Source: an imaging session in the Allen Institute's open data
# A neuron that earns water in the lulls

For eleven minutes, one excitatory neuron in a mouse's cortex controlled a motor. Whenever the cell fired hard, a water port slid toward the animal's mouth. The mouse collected water on 77 of 82 trials and kept succeeding when the task was made nearly three times harder. This looks like an animal that has learned to switch a chosen neuron on.

The cell did grow more active, but there was little sign that it fired on demand. It burst about as often when bursts were useless as when they were needed. It was most likely to fire when the surrounding tissue was quiet, and it nearly stopped while the mouse drank. It was at its most active when there was no task, and late in the session as the mouse's licking dwindled. In those late pauses it fired with 16 other cells while the rest of the circuit quietened. The port may have been wired to a cell that favours the cortex's idle moments.

## The circuit and the task

The cells lay 150 micrometres deep, in upper layer 2/3. The protocol targets motor cortex, although this session's record does not name the area. The mouse, a head-fixed male of about six months, made the calcium indicator GCaMP6s in its excitatory neurons, so that a cell brightened when it fired. A two-photon microscope followed 139 cells at 18 frames per second. It also recorded the neuropil, the mesh of axons and dendrites between cell bodies. Its glow is a rough measure of how busy the local tissue is, though movement and blood flow also affect it.

Each trial began with the port withdrawing and a tone sounding. The brighter the chosen cell, called the conditioned neuron, the faster the port stepped back toward the mouth, with a delay of about a quarter of a second. The port had ten seconds to arrive, and a lick then released water. After a reward, the next trial could not begin until the neuron had dimmed. The same cells were also recorded for 84 seconds with no task. Whether that came before or after conditioning is not documented.

From other work on this task, mice typically raise the conditioned neuron's activity about twofold within 40 trials, while most neighbours change little. Local connections change too, especially among cells active before a trial starts (Daie and colleagues, 2026, bioRxiv preprint). In that study the conditioned neurons were deliberately picked from among the most active cells, with little response to the start of a trial. Except where a source is named, the numbers below come from this one session in one mouse.

## The neuron bursts whether or not it pays

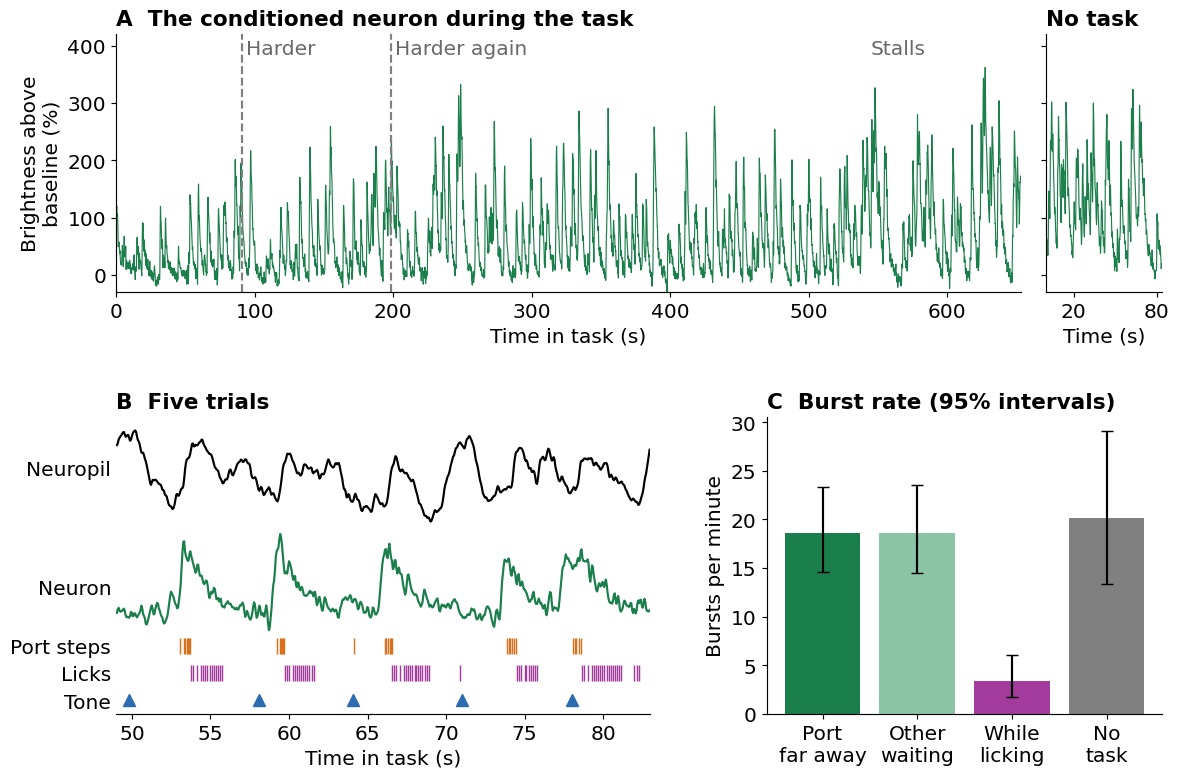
The conditioned neuron produced 153 large calcium transients, called bursts here because each probably reflects several spikes. A typical burst raised the cell's brightness by 125%, rose in a quarter of a second and took 1.1 seconds to fade by half. At 14 events per minute this was the busiest cell in view. The median cell gave 2.8 detectable events per minute.

The port's journey was the work of one or two such events. One burst sufficed for 46 of the 80 arrivals, and two for another 31. The port typically arrived a second after the last burst began.

A cell fired on demand should burst more when the port is far away. This one burst 18.6 times per minute while the port was waiting to be fetched. It also burst 18.6 times per minute in the remaining non-licking time, between trials or with the port already in reach. With no task at all it burst 20 times per minute (panel C). The start of a trial did not clearly trigger it either. There were 21 bursts in the second before trials began and 30 in the second after, a difference within chance.

Some evidence does favour a sense of timing. Counting only moments at least two seconds after the previous burst, the rate was 26 per minute with the port far away and 19 in other waiting (p = 0.11). On 24 trials a burst came just before the start, and its lingering calcium brought the port in 1.0 second, against 3.2 seconds otherwise. Such head starts rose from 5 of 26 early trials to 11 of 27 late ones (p = 0.13). At the hardest setting, real trials took about 2.5 seconds, whereas trials simulated from random moments of the same activity took 3.6. Random moments often run into drinking, however, when the cell is quiet.

A modest preference for useful moments therefore remains possible. The simplest mechanism is a cell that bursts every three or four seconds unless something stops it. A ten-second window will nearly always catch such a burst.

## Its activity grew early, and learning may be why

The neuron did become more active. During the first seven trials, which lasted 50 seconds and held only six bursts, its brightness averaged 23% above baseline. It averaged 49% over trials 8 to 27 and 62% over trials 28 to 71. Bursts became about twice as frequent after those first seven trials, and their size grew from 86% to 128%, with no further trend. The cell's baseline stayed steady, so optical drift is an unlikely cause.

The growth was selective and it mattered. Measured from the first seven trials, it was the second largest increase among the 139 cells, while the median cell barely changed. The port's sensitivity was turned down at about trials 14 and 28, by 2.9-fold in all. Played through the final setting, the activity of the first seven trials would have succeeded only 60% of the time. The activity of trials 28 to 71 would have succeeded 94% of the time. This much resembles the published picture of rapid, sparse learning.

Yet the main step came before the task got harder. From trials 8 to 13 onward, the neuron's further gain was that of the median cell. With no task it averaged 118% above baseline, or about 100% allowing for a brighter image, and that activity would have met the hardest setting 98% of the time.

That recording is probably not the cell's starting point. In the published protocol, the port's range is set from the neuron's median and peak brightness during a rest just before the task. The settings here imply a resting median 33% above baseline and a peak of 170%, close to the first seven trials. About half of the bursts in trials 8 to 71 passed that peak, and the no-task recording spent nearly a third of its time above it. If the protocol was followed, the cell outgrew its earlier resting activity.

The early step coincided with a 7% fall in the neuropil's glow, and the no-task recording showed no such opening fall. One guess is that the mouse began aroused, which suppressed the cell until the animal settled. The mouse may also have learned to settle, which would be a real solution to the task. A lasting, learned increase in the cell's drive fits too, if the no-task recording came afterwards. This session cannot separate these accounts.

## It fires when its surroundings are quiet

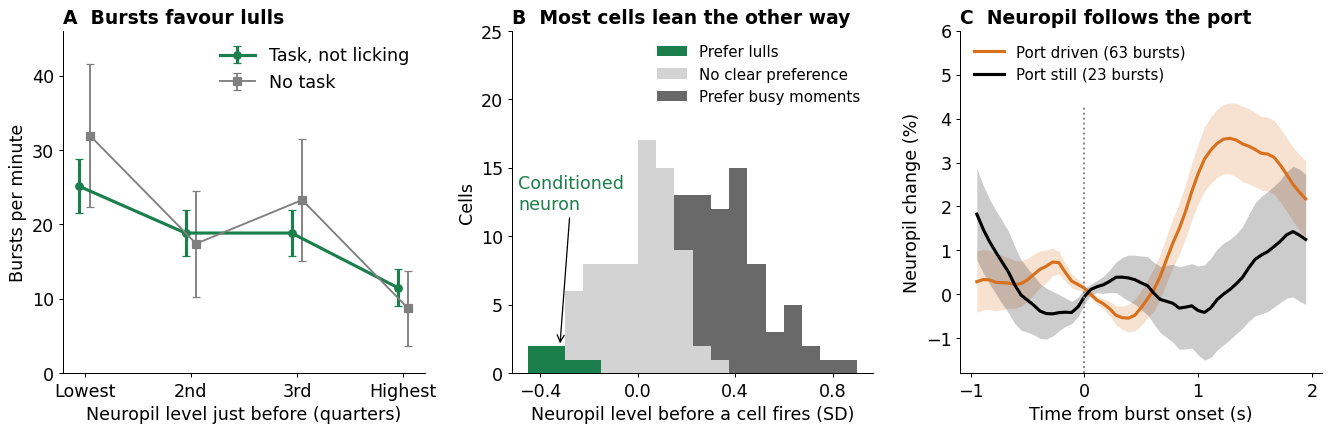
Outside licking, the neuron burst 25 times per minute when the neuropil had just been in its dimmest quarter, and 11.5 times per minute when it had been in its brightest (panel A). Shifting the two signals against each other in time almost never produced so strong a relation (p < 0.001). The preference held in both halves of the session and appeared again with no task, at 32 against 9 bursts per minute (p = 0.03). Lulls made bursts more likely without making them larger.

This put the cell in a small minority. Of the 139 cells, 61 fired reliably more after busy moments and only six after lulls (panel B), or about a dozen by a looser standard. The conditioned neuron was among the three most extreme. The result held in raw fluorescence, so it was not created by correcting for neuropil light. Each cell's leaning was a fairly stable trait. It correlated at 0.69 between the two halves of the session, and at 0.49 between task and no task.

The relation is a bias with clear limits. It was weaker when only the wait for the port was considered (23 against 14 per minute, p = 0.06). It did not hold between recordings, since the neuropil was brighter overall with no task. And the other cells gave little warning of a burst. Their recent activity picked out a coming burst from an ordinary moment 62% of the time in held-out data, where chance is 50%.

Motor cortex neurons in rats are known to differ widely in how closely they follow the local population (Kells and colleagues, 2019, Nature Communications). In the mouse's whisker motor cortex, layer 2/3 cells hyperpolarise when whisking begins, and about half fire less while very few fire more (Sreenivasan and colleagues, 2016, Neuron). A plausible mechanism here is that movement brings a wave of input which excites many cells but reaches this one mainly as inhibition. The cell would then fire when the wave recedes. With no record of inhibitory neurons or body movements to hand, this remains a guess.

## The neuropil surges as the port comes in

A burst did not set off the local circuit. Around its onset, 17 other cells were more active than usual and 38 were less active. Only one trace jumped sharply in step with it, and that was a faint copy, about 6% of the size, probably light spilling from the conditioned neuron itself.

The surroundings responded later. After 63 bursts that drove the port, the neuropil brightened by 3.3% about a second later. After 23 bursts that left the port still, it did not change (p = 0.02; panel C above). But half of those came in the last two minutes, as the task was stalling, and without them the difference was unreliable.

The order of events before each reward was clearer. The conditioned neuron's firing peaked about 0.7 seconds before the first rewarded lick. The port stepped in, and the neuropil climbed by about 6%, most steeply in the last half second. The tongue touched the port a median of 0.16 seconds after it arrived. During this approach the summed firing of the other 138 cell bodies was essentially flat, 2% above its usual level.

The surge may reflect the animal sensing the port, which in the published task carries a pole that the whiskers can feel, or getting ready to lick. A signal strong in the neuropil and weak in cell bodies could be input arriving along axons from elsewhere. It could also be tissue movement as the mouse shifts.

## Drinking quiets nearly half the cells and lines up a few

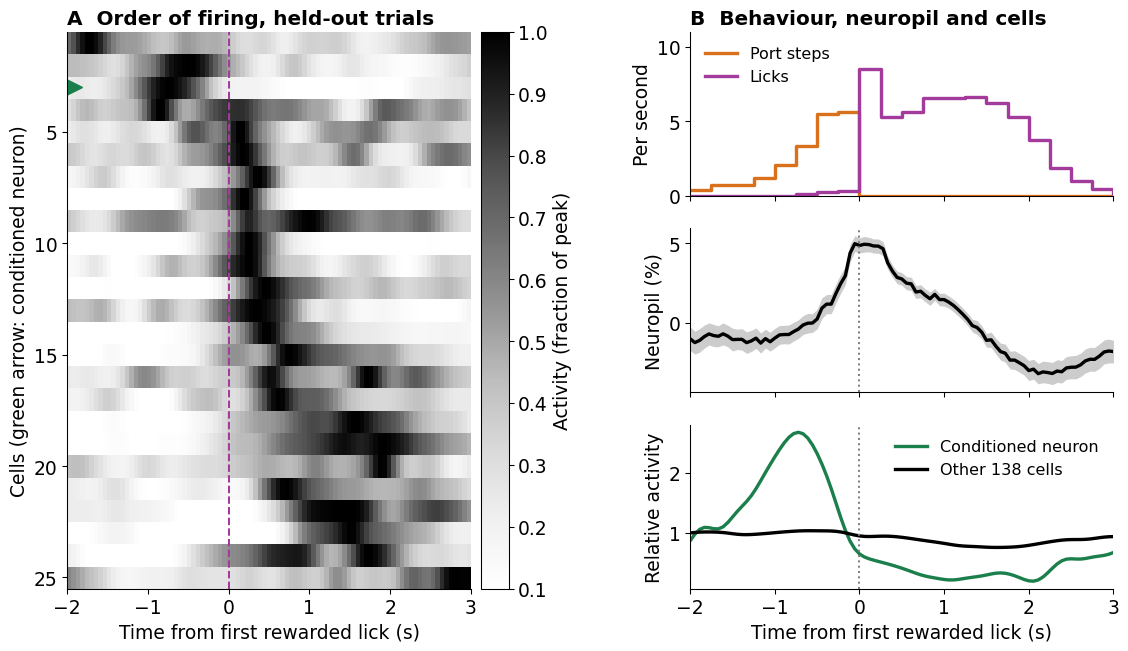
Each reward started a bout of about 15 licks, at seven per second, lasting two seconds. Drinking had the most widespread effect of any task event. In the body of the bout, 63 of the 139 cells (45%) were less active than chance would allow and 18 (13%) were more active. Summed activity fell by a fifth. By comparison, about ten cells stepped up their firing at the start of a trial, when the neuropil brightened by about 3%.

The conditioned neuron was among the suppressed cells, dropping to 3.4 bursts per minute during licking. This was more than recovery from the burst that had fetched the port. At a matched delay after a previous burst, it fired 3 times per minute if the mouse was licking and 17 times if it was not. The task's demand that the cell dim after each reward was thus largely met by the act of drinking.

Against this quiet background, a few cells fired in order. Twenty-five had a clear peak near the reward on half of the trials, and they largely kept their order on the other half, typically to within 0.2 seconds. The rank correlation was 0.90 for the halves in panel A and about 0.75 for a typical split. Four cells, including the conditioned neuron, peaked during or before the port's approach. Ten peaked in the first 0.7 seconds of licking, and eleven later in the bout. The order belonged to the average. On any one trial, a typical member gave a detectable event near its usual time only 26% of the time, and the most reliable managed 58%. Small events will have been missed, so these are lower bounds.

The cells active early in the bout followed the mouse's action. On six trials in which the mouse took more than a second to lick, they did not respond when the port arrived, then responded at full strength to the lick. They could be signalling tongue movement, touch or water, which always came together here. A drinking-related input may excite these few cells and hold down the rest through local inhibition. The rest may instead lose their excitatory drive, since the neuropil also dimmed during the bout.

## A small ensemble joins the neuron when the task stalls

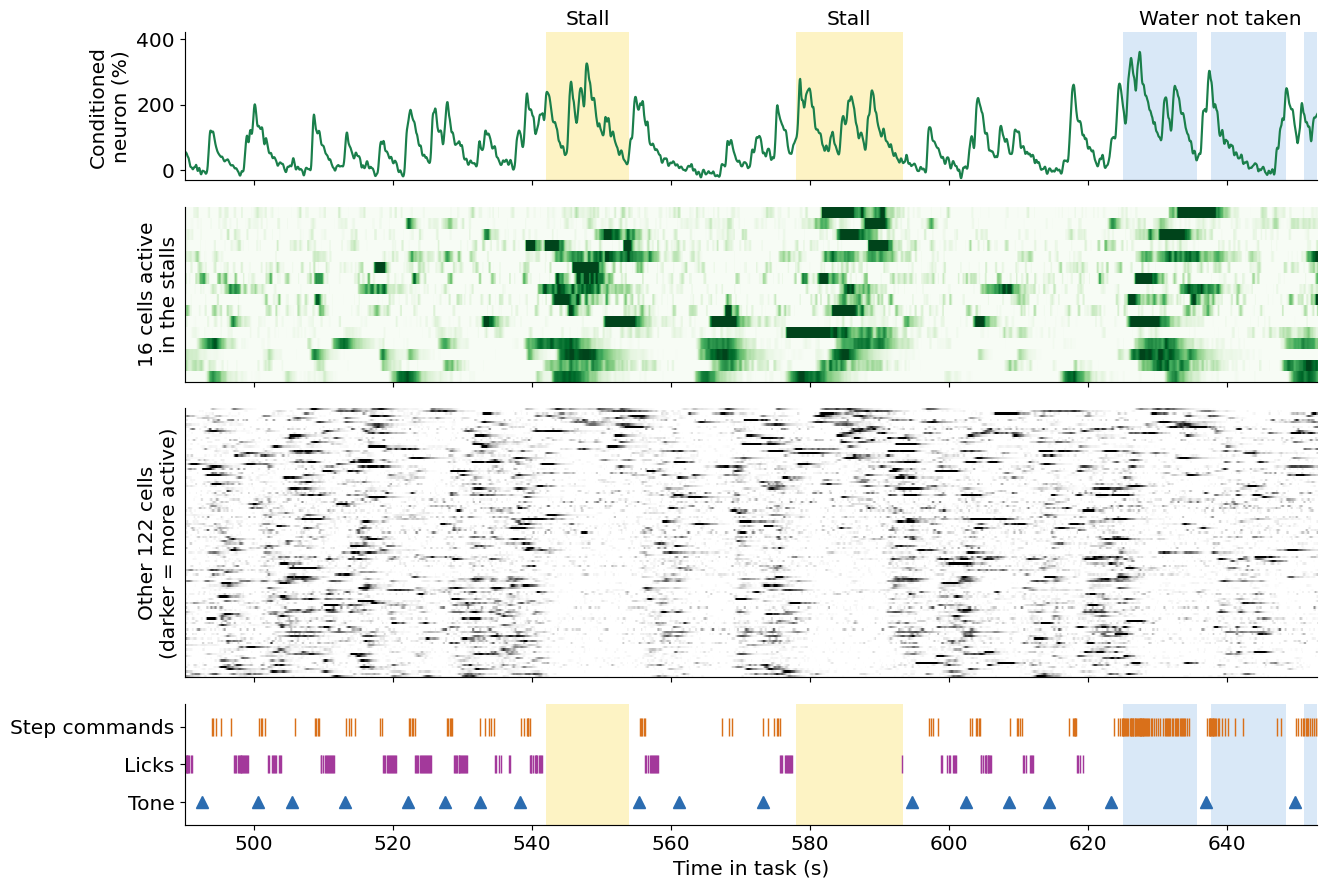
After nine minutes the task began to stall. The conditioned neuron usually dimmed enough to end a trial within two to four seconds of the reward. On two late trials it kept bursting, and blocked the next trial for 14.5 and 17.7 seconds. Over the last two minutes its mean brightness rose to 100% above baseline, while rewards fell from 7.7 to 3.7 per minute. On the final three trials it brought the port within reach in under 1.6 seconds, and no lick was registered. Three of the session's five failures were therefore failures to collect.

During the two stalls the circuit changed which cells were active. Sixteen other cells, 12% of the population, stood out alongside the conditioned neuron. Their event rate rose from 2.5 to 6.6 per minute, while that of the remaining 122 cells fell from 4.0 to 2.2. The neuropil dimmed by 6%, and the summed firing of cell bodies barely changed. The members gave sharp transients at different moments, which a shift in focus would not produce.

These cells were picked out because they were active in the stalls, so the real test lies at other times. Thirteen of the 16 were raised again on the first trial in which the water went untaken. The pattern across all cells on that trial resembled the first stall with a correlation of 0.67, whereas no stretch of the first nine minutes exceeded 0.37. On the next trial, equally without licks, the group stayed quiet, at one event per minute. Imaging ended early in the last. With no task, twelve members were more active than during it, but the group gave only 3.4 events per minute. Earlier in the session it already rose and fell with the conditioned neuron (correlation 0.27, above every time-shifted comparison), and 14 of its members were suppressed by drinking.

One guess is that the mouse was losing interest, and that these cells share an input, or a release from inhibition, that comes in spells of stillness. Licks per trial dwindled from 11 to 7 to 4 before they stopped. But stillness is inferred, and missed tongue contacts cannot be excluded. As the port arrived on the first uncollected trial, the cells that mark the start of licking responded as usual.

## What this session suggests

This patch of layer 2/3 had different cells for different conditions. A large group followed the busy moments, a small ordered group accompanied drinking, and another small group filled some of the long pauses. The conditioned neuron fired with the last. That alone could produce a working cycle: a lull permits a burst, the burst brings water, drinking silences the cell, and its silence allows the next trial.

Learning may have strengthened the bursts that drive this cycle, particularly in the first minute, but a 94% success rate does not by itself show that the mouse could summon them. Choosing a neuron that is very active and indifferent to the start of a trial may sometimes mean choosing a cell of the idle state. If that happened here, the mouse's best way to drive its neuron may have been to keep still and wait.

